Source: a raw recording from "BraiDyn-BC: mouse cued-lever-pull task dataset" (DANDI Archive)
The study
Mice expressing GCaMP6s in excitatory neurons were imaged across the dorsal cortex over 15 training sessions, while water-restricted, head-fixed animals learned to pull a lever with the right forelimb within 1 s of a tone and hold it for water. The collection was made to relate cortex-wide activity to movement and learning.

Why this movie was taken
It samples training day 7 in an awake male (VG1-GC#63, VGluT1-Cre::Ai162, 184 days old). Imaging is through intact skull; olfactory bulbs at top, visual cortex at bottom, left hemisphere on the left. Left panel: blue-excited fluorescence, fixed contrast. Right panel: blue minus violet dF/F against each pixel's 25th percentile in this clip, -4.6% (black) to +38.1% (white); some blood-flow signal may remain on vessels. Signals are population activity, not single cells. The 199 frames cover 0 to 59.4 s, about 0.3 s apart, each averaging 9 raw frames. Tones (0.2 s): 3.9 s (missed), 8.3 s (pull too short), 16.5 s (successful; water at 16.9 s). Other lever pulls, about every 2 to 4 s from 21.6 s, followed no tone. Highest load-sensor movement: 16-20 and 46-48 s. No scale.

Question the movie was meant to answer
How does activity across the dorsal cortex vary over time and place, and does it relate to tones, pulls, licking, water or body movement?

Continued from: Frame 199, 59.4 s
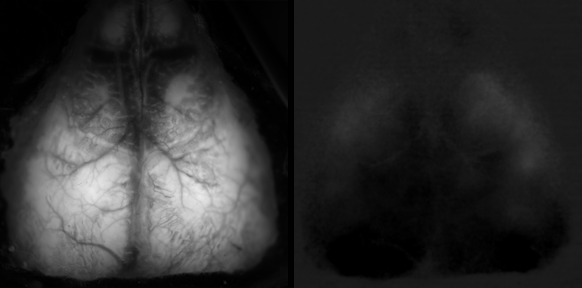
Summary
Excitatory neurons across the dorsal cortex switch between shared, nearly mirror-symmetric active states and bilateral quiet, probably through callosal links and common thalamic or neuromodulatory input; in other mice such bilateral activity is also tightest near the midline (PMC6510533). Activity was mainly lateral at 0.0 s and posterior at 7.2-7.5 s, without a pull. After the rewarded pull, frontal motor and limb-trunk somatosensory cortex dominated (18.0 s). Frontal cortex faded first, limb-trunk cortex followed as heavy movement ended near 20 s, and posterior visual activity outlasted both (21.3 s). Limb-trunk dominance returned during heavy movement at 47.4 s.

From 21.6 s, brief surges accompany every untriggered pull. Some began frontally and reached posterior cortex about 0.3 s later (21.6-21.9, 32.4-32.7, 42.9-43.2, 51.6-51.9 s), some appeared everywhere within one step (9.3, 40.5, 45.9, 55.2 s), and one stayed frontal and lateral (38.1 s). Most collapsed within about a second. Deep quiet separated bouts (36.0, 42.3, 50.7 s), and rear visual cortex ended low at 59.4 s. Raw fluorescence rises and falls with the corrected signal in all areas, so the changes are not made by the blood-flow correction; vessels carry an additional signal.

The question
The movie answers much of it. Activity varies within fractions of a second and differs by area. Pulls are the clearest link to time: averaged over 17 pull onsets (the second of two close pulls omitted), frontal cortex rises from about 1% to 16-18% and right posterolateral cortex from about 0% to 21% within 0.3 s, larger than at any shifted set of times. Six pulls had no lick contact (40.4, 42.9, 51.6, 53.5, 55.1, 57.9 s), so licking is not needed. Frames cannot show whether activity or lever moves first. Body movement is the best link to place: limb-trunk activity follows the 2 s load-sensor record (correlation about 0.9, against 0.4-0.7 elsewhere) and is sustained after pulls with prolonged licking and movement (16.6, 25.4, 29.5, 45.8 s). The first two tones evoked nothing clear for about 1 s, and the third is followed at once by its pull. No consistent left-sided forelimb signal appears. Surges without a pull (2.4, 7.2 s) show that pulling is not the only trigger. Water cannot be separated from movement with one reward. Learning cannot be judged from one session.

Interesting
1. Limb-trunk cortex lags or stays dark during brief pull surges (21.6, 42.9, 51.6 s) but outlasts other areas when the mouse licks and moves. Body feedback probably drives it, separately from a shared pull-linked drive. I am fairly sure of the pattern, less of the cause. Body video and thalamic recordings, or blocking sensory input, would test it.

2. The olfactory bulbs follow the cortex, rising about 0.6-0.9 s after its peaks, which makes them look opposed to it (41.1, 49.8, 55.8 s). Sniffing, neuromodulation or a slow blood-flow signal could explain this. I am sure of the delay but not of its origin. Recording respiration and the violet channel there would test it.

3. Rear visual cortex stays near baseline while other areas surge at 53.7 and 58.2 s, on the left alone at 34.2 s, yet joins strongly at 45.9 and 55.2 s. Local suppression, arousal or gaze could gate it. My confidence in the cause is low; retinotopic mapping, eye video and electrophysiology would help.

4. Retrosplenial strips brighten before several untriggered pulls (25.4, 45.8, 51.6, 53.5 s) but not most, so a preparatory role is only a guess that many more pulls could test.

